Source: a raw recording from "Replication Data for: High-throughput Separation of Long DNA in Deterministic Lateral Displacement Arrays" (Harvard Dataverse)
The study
The authors drive purified, dye-stained DNA by pressure through PDMS micropillar arrays (deterministic lateral displacement, in which successive pillar rows are slightly shifted sideways) and record where across the channel the DNA travels, for different DNA lengths, concentrations, flow speeds and array designs. There are no cells or enzymes; motion is passive transport.

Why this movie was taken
It is one of a set comparing two devices with different row shifts (1/50 and 1/20) over a range of pressures, using dilute phage T4 DNA (166 kbp, 2.3 µg/mL) in 0.9x TE with Pluronic. This one is device 1 (row shift 1/50, pitch about 18 µm, gaps 2.8 µm) at 200 mbar, mean gap speed about 1500 µm/s (inferred). The view is the outlet region; the sample was fed in along one side, next to DNA-free buffer. Flow runs bottom to top (inferred). Grey is widefield fluorescence of YOYO-stained DNA; pillars are unstained. 10x, 1.6 µm/pixel; 220 consecutive frames, 51.7 ms apart, 50 ms exposure, from 54.28 to 65.61 s of a 120 s recording; flow start unknown. DNA moves several pitches per frame, so it is motion-blurred and apparent pattern motion may be aliased. Lightly smoothed, fixed contrast, gamma 0.7; brightness is not comparable between movies.

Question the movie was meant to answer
How is the DNA distributed across the array width at the outlet at this pressure, and is that distribution steady over time?

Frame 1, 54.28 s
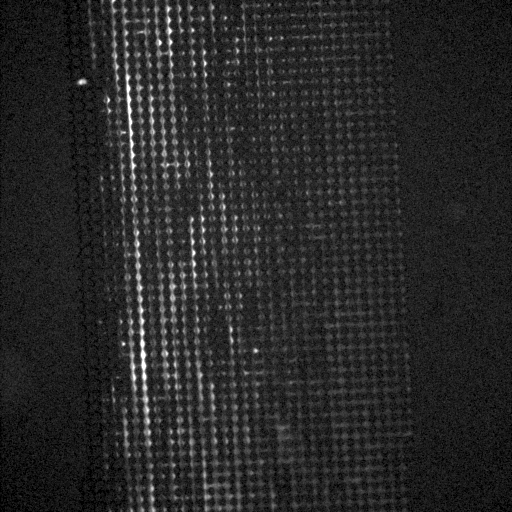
This system is phage T4 DNA carried by pressure-driven flow through a dense pillar array, with no cells or enzymes acting on it. At rest, a 166 kbp molecule forms a random coil, probably about as wide as the 2.8 µm gaps. Rigid particles above a critical size, roughly 0.6 µm by the usual estimate for this gap and shift, bump along the tilted pillar columns, whereas smaller ones zigzag with the mean flow. DNA is soft, and shear at these speeds should stretch it far faster than it can relax, so its effective size may fall and its path may change. The experiment asks where the DNA exits and whether that position holds.

Here the DNA is distributed unevenly. Most occupies the left half of the array, concentrated in a few column lanes, while a fainter population extends nearly to the right wall; the leftmost columns are almost empty. The strongest lane runs for about 40 pitches, far beyond one molecule's blur of a few pitches, so it must carry a train of many molecules. Patchy neighbouring lanes suggest that DNA arrives in uneven groups. A few compact spots may be stuck DNA or aggregates; one frame cannot establish this or steadiness.

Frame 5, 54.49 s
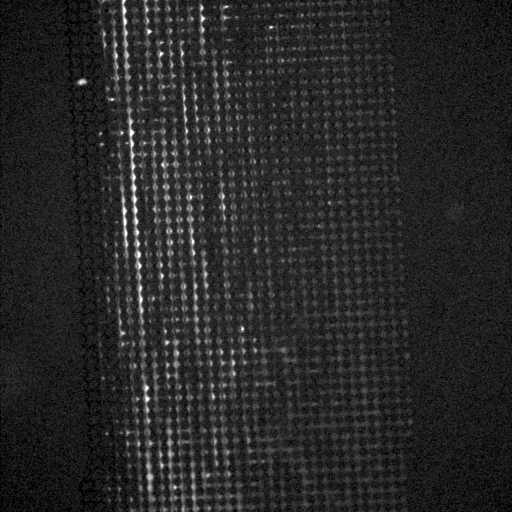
The DNA moves as coherent trains along the pillar columns, and fresh groups replace departing ones while the overall distribution stays put. One short group in the left half can be followed through the interval. It advances downstream about three pitches per frame, roughly 1,000 µm/s, at a nearly constant rate and keeps to its tilted lane. This speed is of the same order as the estimated gap speed, and the group's isolated edges make aliasing unlikely. It supports the inferred flow direction and suggests that the DNA is carried without lasting arrest.

The strongest lane stays in the same column while its brightest stretch moves downstream and a dimmer stretch follows. Its lane position therefore persists although its DNA load fluctuates, perhaps through uneven feeding or bunching inside the array. The spot beside the left wall does not move, so it is probably stuck DNA or debris. Compact spots at the stream's left edge hold their place for about three frames and then vanish, and one at the right margin is gone within about 0.1 s. DNA moving at stream speed would blur over about three pitches, so these are probably molecules held briefly and released. About 0.2 s is too short to establish steadiness.

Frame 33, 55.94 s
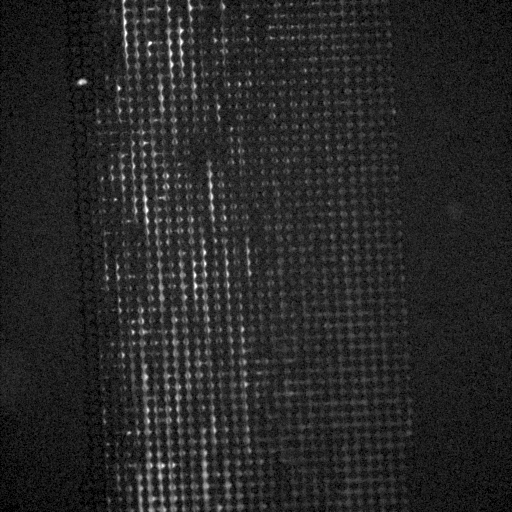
The array keeps delivering most DNA through its left half, but the DNA's division among individual lanes keeps changing. At the roughly 1,000 µm/s measured earlier, this interval is long enough to replace the mobile DNA in view, so a persistent bias comes from newly arriving molecules.

The long, dominant train has given way to shorter groups spread over several columns, and the load of its column has fallen to about half. That column still carries bright stretches near both ends of the view, but the strongest mid-array stretch now lies one column to the right. A DNA-poor pocket has also appeared within the main stream. Meanwhile the faint population toward the right wall changes little. Uneven feeding, or bunching and dispersal upstream, probably causes these fluctuations; molecules need not have switched lanes here.

The spot by the left wall stays fixed, while other compact spots at the stream's left edge have come and gone, as expected of brief retention. The broad profile looks stable over 1.5 s; lane occupancy is not.

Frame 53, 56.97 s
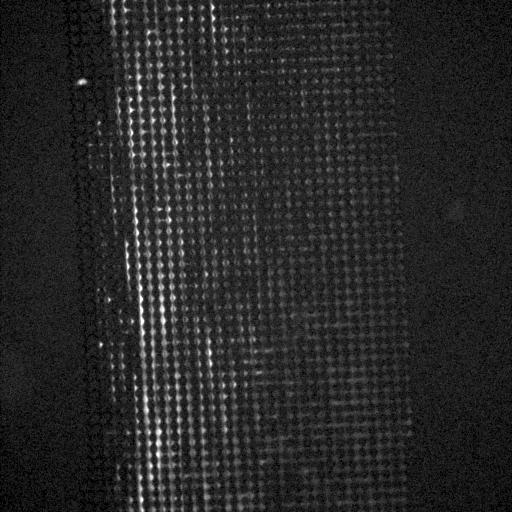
The DNA is now concentrated in the left part of its broad stream, where neighbouring columns carry long trains at once. These trains built up over roughly the second half of the interval, and now extend through much of the array, whereas lanes in the middle carry less. The interval is a little more than one passage through the view, so this reflects newly delivered DNA. Because four adjacent lanes brightened together, a dense patch spanning several pitches probably arrived from upstream, through uneven feeding or collective bunching; DNA crossing between lanes here is not established. The former DNA-poor pocket has refilled, and the faint population toward the right wall is nearly unchanged.

A few compact spots have appeared left of the main stream, where the sparse DNA travels at only about 600 µm/s against roughly 1,100 µm/s in the stream. DNA at full stream speed would blur over about three pitches per exposure, so these spots are probably molecules or clumps briefly slowed or caught on pillars. The lateral bias persists, but its profile is not fully steady.

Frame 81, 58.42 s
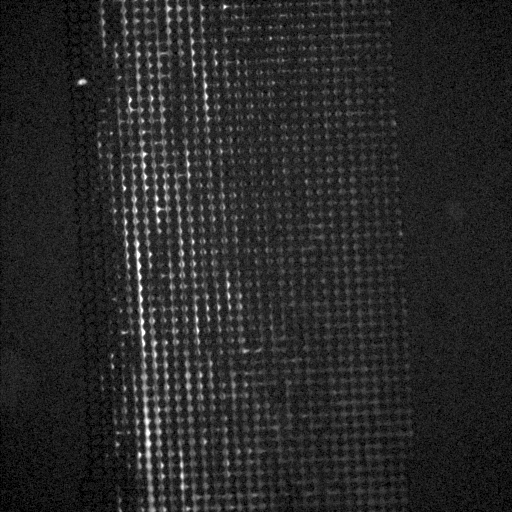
The array delivers DNA repeatedly through one favoured column near the left edge of the main stream. A single dominant train now spans more than half the view, in the same column that was already strong. Its right-hand neighbour carries about as much as before, but the next lane has lost about a quarter of its load, so the favoured lane stands out more. Between these moments the favoured column's total load stayed nearly level while bright and weaker stretches moved through it, the last being a DNA-poor stretch followed by the present train. The interval exceeds one passage, so new DNA refilled a lane that stays put, which points to a persistent transport or inlet bias.

Some columns farther right also carry shorter bright groups near the outlet end, while the faint population toward the right wall hardly changes. Short bright bridges between columns, especially at the main stream's right margin, may be DNA draped around pillars or passing sideways between rows, but net lane crossing is not shown.

The most distinct compact spots left of the stream soon vanished, so they were not permanently stuck.

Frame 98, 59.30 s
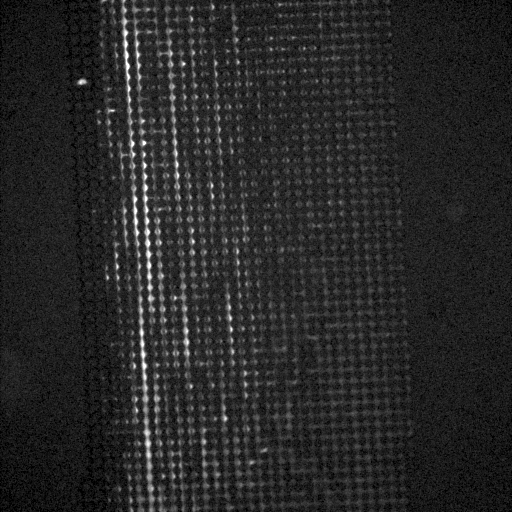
The array keeps loading one favoured column, and its right-hand neighbour now carries a second dense train. The leading part of the earlier train moved downstream to the outlet end within about 0.3 s, at roughly the speed measured before, while DNA arriving behind it kept the column filled. Later, a bright stretch in the neighbour advanced along its own column. The two lanes therefore need not be exchanging DNA, even though the brightest stretch shifts between them along the array.

At a 1/50 row shift, a zigzagging particle should change column about once per 50 rows, close to the length in view. A lane continuous across nearly all of it therefore favours bump-like transport for much of this DNA, but does not prove it. Which lane dominates probably depends on uneven supply or bunching upstream.

Shorter groups pass through lanes farther right, and the faint population toward the right wall stays nearly constant. After about one more passage time, the left bias is steady, although the load per lane still is not.

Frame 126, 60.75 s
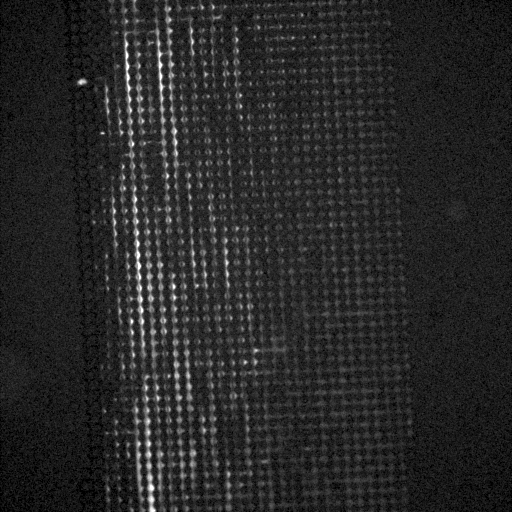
The array still delivers most of its DNA through the same favoured column, which has stayed almost continuously loaded while denser and weaker stretches followed one another down it. Over nearly two passage times its total load varied by only about a tenth, and no break in it exceeded about four rows. Now a short weaker stretch separates the train in mid-array from fresh DNA entering behind it. Steady refilling of the same column again fits bump-like transport.

Two columns a few positions to the right carry a strong group near the outlet end, and short groups occupy columns at the stream's left edge, so the load is less concentrated.

Sideways bridges recur near one site at the stream's right margin while DNA passes. A repeatedly snagging pillar or a local flow disturbance could explain them better than random crossing, though neither is resolved. The faint population farther right remains nearly unchanged: lateral bias holds, lane loading fluctuates.

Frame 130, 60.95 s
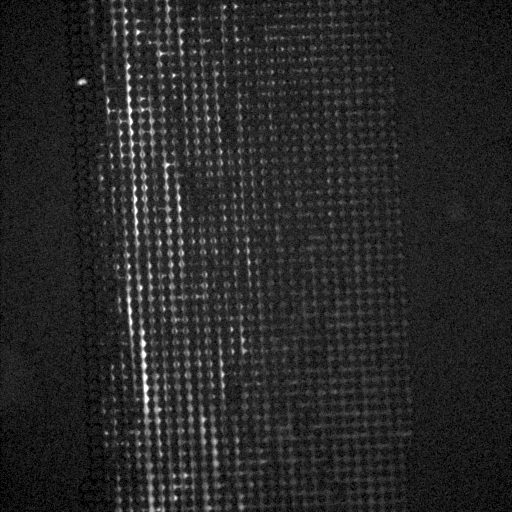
The DNA entering behind the weaker stretch has moved downstream as a dense train and now fills the middle of the favoured column. Its brightest stretch advances about three pitches per frame, close to 1,000 µm/s, matching the earlier speed. The older train moves ahead of it toward the outlet, and the weaker stretch between them becomes indistinct, probably because scattered molecules occupy it or the trains spread as they travel.

A second train advances beside the first in the column to its left, each keeping to its own lane. DNA in a pair of columns farther right also moves downstream together as the preceding group exits. Lanes in the same flow advance at similar rates, so parallel motion needs no lane crossing, and it does not show that neighbouring trains belong to one patch.

The sideways bridge at the stream's right margin fades within about 0.1 s, while others light up in adjacent rows of the same margin and elsewhere in the stream. Lighting and fading in turn at nearby places is what a site that briefly catches or diverts passing DNA would show. The left bias and faint right-hand population persist.

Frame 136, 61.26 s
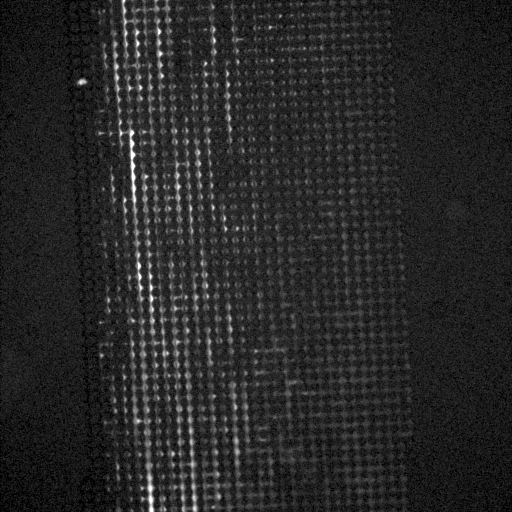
The DNA passes as staggered trains in adjacent columns, so a thinning of the favoured column need not interrupt delivery. The train one column to its left has travelled from mid-array to near the outlet, at a little over three pitches per frame, and its tail stays almost level with the front of a new dense train in the favoured column. The brightest path thus appears to step sideways, but the step itself moves downstream, so it marks two co-travelling trains rather than a fixed crossing point. A sideways link at the new front may be DNA draped between columns; transfer is unproven.

The pair farther right has mostly moved out, and the DNA-poor pocket beside it also advanced toward the outlet. Drifting gaps as well as patches favour density variation created upstream, by feeding or bunching, over local pillar blockage. New angular links at the stream's right margin are probably brief draping. The left bias holds.

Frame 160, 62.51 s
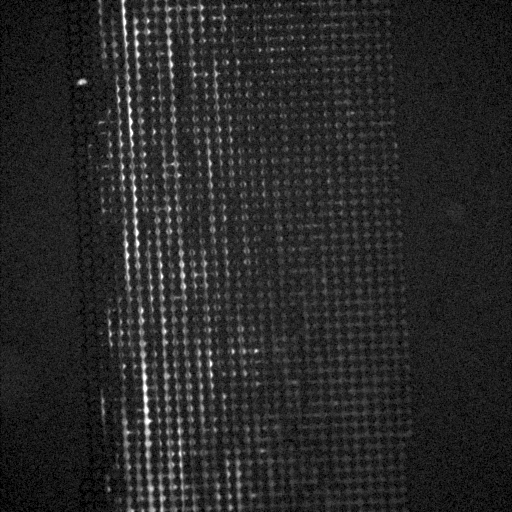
The array has refilled the same favoured column after about one and a half passages, so the lateral bias again outlasts the DNA that was in view. Successive dense trains moved down this column, sometimes alongside a train in an adjacent column. DNA now marks it along almost the whole view, with a weaker stretch between two bright ones. This again fits bump-like transport with an unsteady supply. Farther right, the earlier groups have cleared and other short ones have entered, while the faint right-hand population hardly changes. Short groups also pass along the stream's left edge, so that edge fluctuates by a few columns.

DNA links columns sideways repeatedly at the same place on the stream's right margin, and some links beside the favoured column also come back in rows used before. Some pillars probably catch or drape passing DNA repeatedly, although a small flow disturbance could do the same. The favoured lane continues past its links, so any catching there does not block it.

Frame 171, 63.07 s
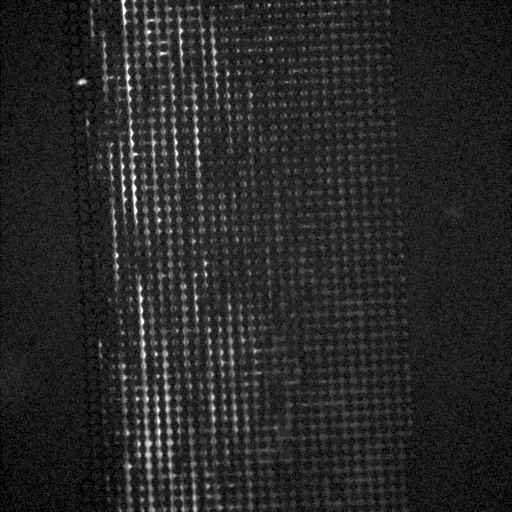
The array still loads the favoured column, but its supply has broken into two successive batches. The dense train moved on and fills the outlet half of that column, while a new one has entered behind it. The DNA-poor break between them, about five rows long, advanced about three pitches per frame, again near 1,000 µm/s. It therefore arrived from upstream and is not a blockage of the column. Some neighbouring columns thin at about the same level, which a shared lull in supply or chance overlap of independently fluctuating lanes could produce.

A train also travels two columns to the left, so the stream's left edge is better filled, and short groups pass through several columns to the right. These shifts alter lane shares over less than one passage, while the faint right-hand population barely changes.

The sideways links at the stream's right margin keep reappearing at the same two neighbouring rows while DNA moves past. This strengthens the case for a local snag or flow disturbance there; neither is resolved, and net lane crossing remains unproven.

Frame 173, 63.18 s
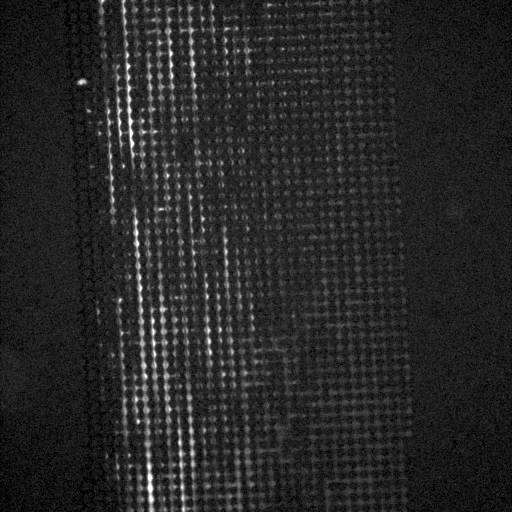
The favoured column is delivering its two batches one after the other. The leading train is leaving through the outlet end while the new one fills the middle of the view. Its front advances about three and a half pitches per frame, near 1,250 µm/s, and the DNA-poor break travels ahead of it. The train two columns to the left and a group farther right move downstream at a similar pace in their own lanes. A break that moves with the DNA came from upstream and rules out blockage of this lane. Another train is entering a few columns to the right of the favoured one.

Against this moving DNA, a small sideways link beside the favoured column stays in the same row across about 0.1 s, and a brighter link a few columns to its right holds its place for at least two successive frames. Freely carried DNA would have moved several pitches, so these are probably molecules briefly hooked on pillars, or sites where passing DNA repeatedly drapes. Neither stops the neighbouring trains. The left bias and faint right-hand population persist.

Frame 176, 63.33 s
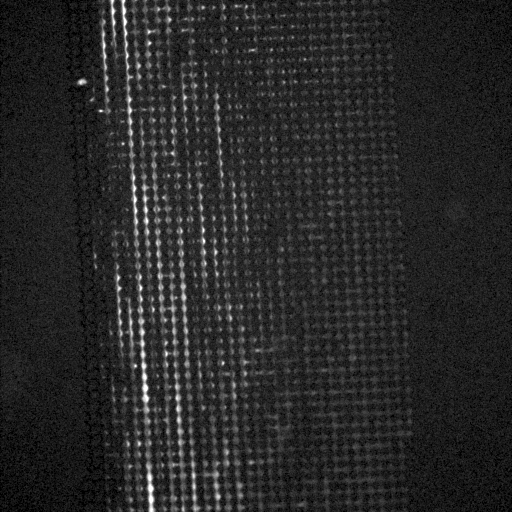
The DNA train entering the favoured column has caught up with the one ahead, so two batches have merged into an almost continuous lane. The DNA-poor break between them narrowed from about four and a half pitches to three and then one in successive frames, then filled. Within this column the new front advanced about four pitches per frame (roughly 1,400 µm/s), whereas the tail of the older train advanced only about two and a half. DNA in one lane thus travels at a range of speeds, so fronts outrun tails and trains mix, probably because molecules sample different streamlines or are briefly delayed at pillars. The front of a train farther right also advanced about four pitches per frame.

A sideways link a few columns right of the favoured lane kept its row for about 0.15 s, brightening and then fading while DNA passed, which supports brief hooking and release, though repeated draping remains possible. New trains entered left of the favoured lane. The left bias and faint right-hand population persist.

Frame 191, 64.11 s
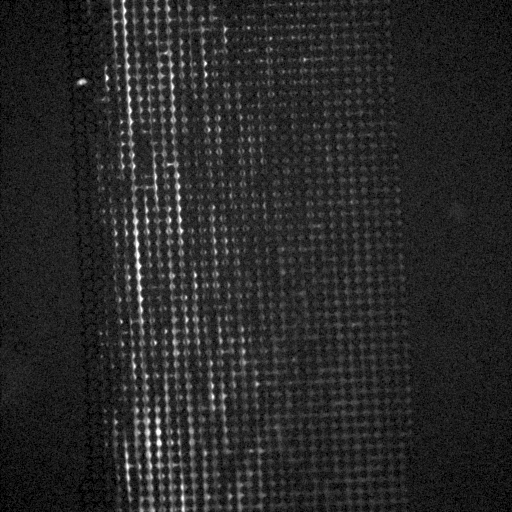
The array keeps its left bias, but upstream supply has again split the favoured column into batches. After filling most of the column, the older train is leaving through the outlet end, and a shorter one follows beyond a DNA-poor break. The new front moved about six pitches in 0.1 s, near the earlier 1,000 µm/s, and a train four columns to the right kept similar pace in its own lane. Earlier, a train two columns to the left also passed through without changing lanes. More DNA is entering the favoured column and its neighbours.

A sideways link joins the favoured column to lanes on its right, in the same row for about 0.1 s while trains advanced past. Hooking, or repeated draping at one site, is likely. The DNA-poor pocket lies just downstream of it, so local retention might contribute, but the break in the favoured column arrived from upstream, which favours uneven supply. The faint right-hand population hardly changes.

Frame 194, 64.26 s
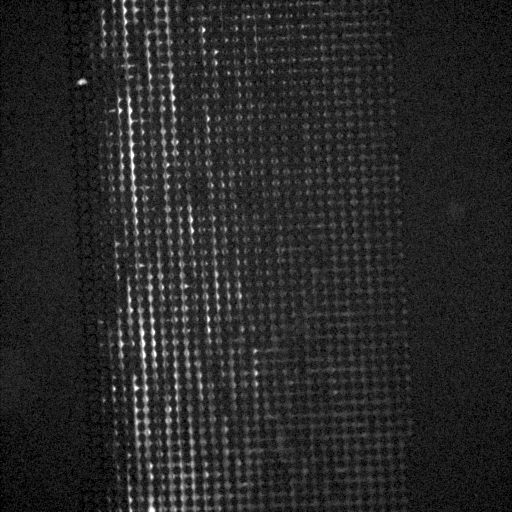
The array is passing the next batches of DNA without shifting its lateral bias. The favoured column's shorter train moves toward the outlet, its front advancing slightly over three pitches per frame (about 1,100 µm/s). A DNA-poor break follows, then a denser batch paired in this column and its right-hand neighbour. That pair moves about three pitches per frame. In the neighbour the batch lengthens from about six to nine pitches and dims within 0.15 s as its front outruns its tail, suggesting dispersal as molecules sample different streamlines or pause at pillars; in the favoured column it does not dim. Both trains keep their lanes, so crossing is not needed.

The DNA-poor pocket beside the favoured column also travels nearly to the outlet at about stream speed, and the link behind it is gone. This argues against my last suggestion that local retention helped make the pocket; uneven upstream supply fits better.

At the stream's right margin, a sideways link holds its row over about 0.1 s while a train moves up to it, again suggesting hooking or repeated draping. The faint right-hand population is essentially unchanged.

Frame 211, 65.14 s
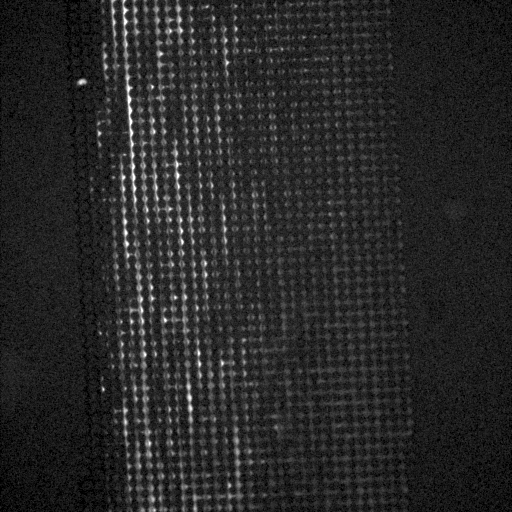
The array delivered another long dense train down the favoured column. Refilling over about one passage time again supports a persistent transport or inlet bias. DNA filled most of this column by about 64.6 s and kept it loaded through 64.8 s. Now the train occupies mainly the outlet half, with weaker DNA behind it spread over neighbouring lanes, again a fluctuating supply.

Four columns to the right, a compact train entered near 64.7 s and travelled to the outlet third at roughly 3.5 pitches per frame (about 1,200 µm/s). It kept its lane and another train now follows, so that column is also loaded repeatedly without needing lane crossing.

Sideways links at the stream's right margin recur in the same few rows but in different columns. This weakens the idea of one snagging pillar; a local flow or array irregularity, or catching at several pillars, fits better. The faint right-hand population is nearly unchanged.

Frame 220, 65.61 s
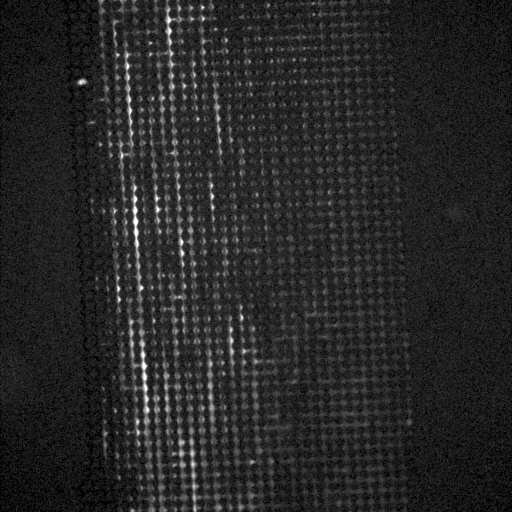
The array keeps its left bias as the favoured column's long train leaves through the outlet and three shorter batches follow, separated by DNA-poor breaks. All three advance about three pitches per frame.

About eight columns farther right, a train near the inlet end at the last note has travelled some 32 rows in its own lane, at about 1,200 µm/s. Another, four columns from the favoured one, reached the outlet end similarly. One such run is weak evidence, since a zigzagging particle changes column only once per 50 rows. Taken together, though, each lane's load near the outlet follows its own load 38 rows upstream and not its neighbours', which favours bump-like transport.

Sideways links left and right of the favoured column held their rows for about 0.15 s while trains passed, suggesting brief hooking or repeated draping. The faint right-hand population hardly changes in brightness.

Over these 11 s, about two thirds of the signal stays in the left half: the broad distribution is steady, but lane loading fluctuates within fractions of a second. Lanes fluctuate almost independently, so chance arrival of molecules may suffice; without an inlet view, uneven feeding and bunching cannot be excluded.

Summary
Pressure carries T4 DNA passively through the pillar array, so its exit position depends on where it enters and whether it bumps along columns or zigzags between them. Here the DNA travels along tilted columns at about 1,000-1,200 µm/s on average, crossing the view in 0.7-0.8 s; fronts reach 1,400 µm/s and sparse DNA at the stream's left edge moves at only 400-700 µm/s. From 54.28 s most lies in the left half, with the leftmost columns almost empty and a faint signal reaching the right wall. One column near the stream's left edge carries the most DNA throughout. Its load is lowest near 55.9 s, about half the starting value, and highest near 58.7 s, with trains and gaps moving through it (a break at 63.07 s, a merger at 63.33 s, shorter batches at 65.61 s). A lane's load near the outlet follows its own load 38 rows upstream, not its neighbours', and the mean stream runs along the columns from inlet end to outlet end of the view. At a 1/50 shift this favours bump-like transport. Brief sideways links suggest DNA hooking or draping on pillars, without evident blockage or transfer to neighbouring lanes.

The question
About two thirds of the signal (68%) leaves through the left half, within a broad stream whose strongest lane lies near its left edge. Over 11 s, or roughly 15 passages, that share stays within 65-70% from frame to frame, and the mean position of the signal drifts left by only about half a column. One-second profiles keep the same shape, but the favoured lane's load over the view varies about twofold and local loads change within fractions of a second. So the broad distribution is steady and lane loading is not; one 11 s segment cannot reveal slower drift. The same column is also the strongest in the companion recording at 100 mbar, so its preference belongs to the device or its feed, not to this moment. The left bias alone does not prove bumping, because the DNA was fed along one side and the inlet is not shown.

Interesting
1. DNA seems to travel in trains despite dilute loading, yet lanes fluctuate almost independently, and shared gaps are no commoner than chance. Bright stretches stay correlated over only a few pitches, close to one molecule's blur and length. Random arrival of molecules may therefore explain much of the pulsing. Slower changes, such as the joint brightening of four lanes by 56.97 s, still suggest uneven feeding. The collective DNA waves known in pillar arrays were seen with λ DNA at 400 µg/mL, above overlap (PMC10603618), far more concentrated than here. Image inlet and outlet together and vary the concentration.

2. Sideways links hold their rows for 0.1-0.15 s and recur at particular sites, above all in four neighbouring rows at the stream's right margin, which also stand out at 100 mbar. A fixed irregularity of the array or flow there is likely; whether molecules hook, drape or are swept sideways is not resolved. Image single molecules at high magnification and millisecond exposure, and map flow with beads.

3. The faint right-hand pattern keeps its brightness within a few per cent, but its weak flicker moves downstream at about 1,300-1,400 µm/s, faster than the main stream. At least part of it is therefore DNA in transit, perhaps smaller, zigzagging fragments; adsorbed DNA or dye may add a steady background. Stop the DNA supply while maintaining buffer flow: adsorbed signal should stay. Sizing the DNA collected from that side would test for fragments.

